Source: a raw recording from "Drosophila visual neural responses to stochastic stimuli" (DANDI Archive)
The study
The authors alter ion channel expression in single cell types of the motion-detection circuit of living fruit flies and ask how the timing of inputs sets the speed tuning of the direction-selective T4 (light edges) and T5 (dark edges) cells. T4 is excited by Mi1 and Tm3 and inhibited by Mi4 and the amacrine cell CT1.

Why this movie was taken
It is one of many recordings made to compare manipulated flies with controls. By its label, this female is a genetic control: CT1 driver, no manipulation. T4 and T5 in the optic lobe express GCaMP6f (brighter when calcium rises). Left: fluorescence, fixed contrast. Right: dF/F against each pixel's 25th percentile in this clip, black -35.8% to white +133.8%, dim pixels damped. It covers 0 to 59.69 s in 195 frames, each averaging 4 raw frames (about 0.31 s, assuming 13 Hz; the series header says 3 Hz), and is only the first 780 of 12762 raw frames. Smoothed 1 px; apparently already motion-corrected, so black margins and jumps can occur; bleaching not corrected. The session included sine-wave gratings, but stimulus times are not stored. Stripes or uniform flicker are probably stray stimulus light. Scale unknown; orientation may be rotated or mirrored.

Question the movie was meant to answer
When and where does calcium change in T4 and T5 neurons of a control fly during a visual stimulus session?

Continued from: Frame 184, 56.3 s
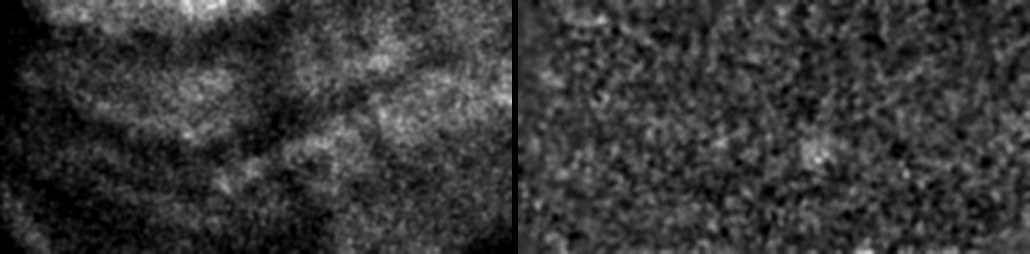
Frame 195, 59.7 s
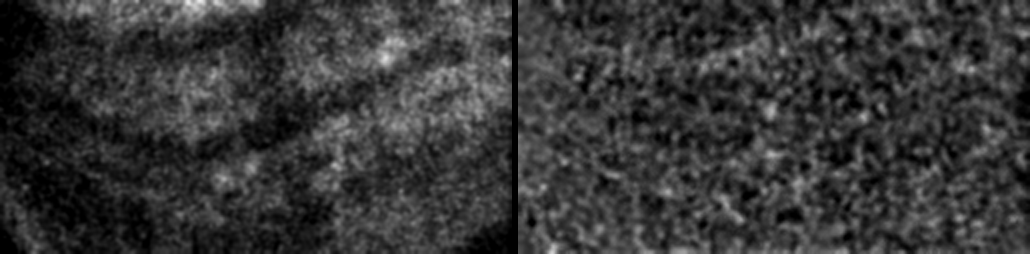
The T4/T5 population ends the clip close to resting calcium, after one more brief local candidate. At 56.6 s a diffuse patch of neurites low in the labelled tissue rises by about three quarters and is gone by 56.9 s. It stands clear of the noise, so a short calcium rise in a few neurites is likely, but it fills only one averaged frame.

The gap-facing site that rose repeatedly is quiet by 56.9 s. A short, elongated signal beside it at 57.5 s, only a faint remnant by 57.8 s, does not exceed the noise once the shift is allowed for, and its stretched shape along the band border amid weak streaks fits displacement.

At 56.9 s a dim labelled strip at the outer tissue edge and two neighbouring bands brighten together, probably because the brain shifts. The bands' brightening has largely gone by 57.8 s, while the strip fades more gradually, leaving little by 59.7 s. A slow local calcium decline cannot be excluded, but gradual return of the tissue is likelier. The compact bright structure stays prominent without a matching dF/F rise, and no neurite band responds as a whole.

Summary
T4 and T5 compute motion direction from the relative timing of their inputs. In T4, excitation from Mi1 and Tm3 must coincide with release from Mi9 inhibition [PMC8891015], while Mi4 and CT1 suppress the cell. GCaMP6f reports the resulting calcium.

Calcium rose in brief, local bursts between long quiet periods. From 0.0 to 1.2 s several foci and a strip across neighbouring bands were active in one part of the neuropil, and a separate process rose at 0.6 s. That process was active again at 28.0 to 28.6 s. A stronger burst at 32.0 to 34.2 s reused it and the early site, then moved along a band. A crescent followed at 35.4 to 35.7 s, a single outer focus at 47.4 to 48.3 s, and sites on both sides of the gap took turns at 53.5 to 56.3 s, strongest at 54.5 s.

Paired streaks, including those at 7.1, 23.1 to 23.7, 44.9, 48.3 and 52.9 s, were brain movement. Two slow field-wide swells, at about 10 to 25 s and 33 to 48 s, also brightened dark gaps and were probably stray display light.

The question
The movie answers this partly. Calcium rose at 0.0 to 1.2, 28.0 to 29.8, 32.0 to 34.2, 35.4 to 35.7, 47.4 to 48.3 and 53.5 to 56.3 s, each time in small sites or short stretches of band. Single-frame candidates at 12.0, 18.8, 20.0, 24.6 and 56.6 s are weaker. The frames at 8.9, 26.5 and 45.2 s show the usual quiet state, and no whole layer visibly responded.

The background swells make a blank, unchanging screen unlikely, but stimulus times are still missing. The movie therefore cannot prove that a rise was visual, or give its direction, speed or cell type (T4 or T5). One control fly without a manipulated counterpart cannot test the role of input timing.

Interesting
1. The background swells have a similar time course in four other flies of the data set, three of them controls, as one shared stimulus programme would give. Those flies also burst near 0, 12, 24, 34 and 47 s. This fly's bursts near 0, 32 to 34 and 47 s agree, but it was nearly silent near 12 and 24 s and active at 28 to 30 and 53 to 56 s. Its imaged cells may view another part of the screen, or some bursts may be spontaneous. I am fairly sure of the shared light, not of its link to each burst. Aligning all recordings to dark-pixel brightness would test it.

2. Activity moved along bands, outward at 28.6 to 29.5 s and the other way at 33.2 to 34.2 s. The process and the early site also came on in different orders at the start and at 32 s. Edges moving in different directions could cause this. The movement of activity is fairly certain; its cause is a guess. Mapping each site's receptive field and preferred direction would test it.

3. Brain movement came in bouts, in changing directions. In flies, walking or flight can broaden the speed tuning of motion-sensitive neurons, though not in every study [PMC4443275], so the bouts could mark changes of state. The movement was measured; the behavioural link is a guess. Filming the legs and proboscis during imaging, then comparing T4/T5 responses across states, would test it.

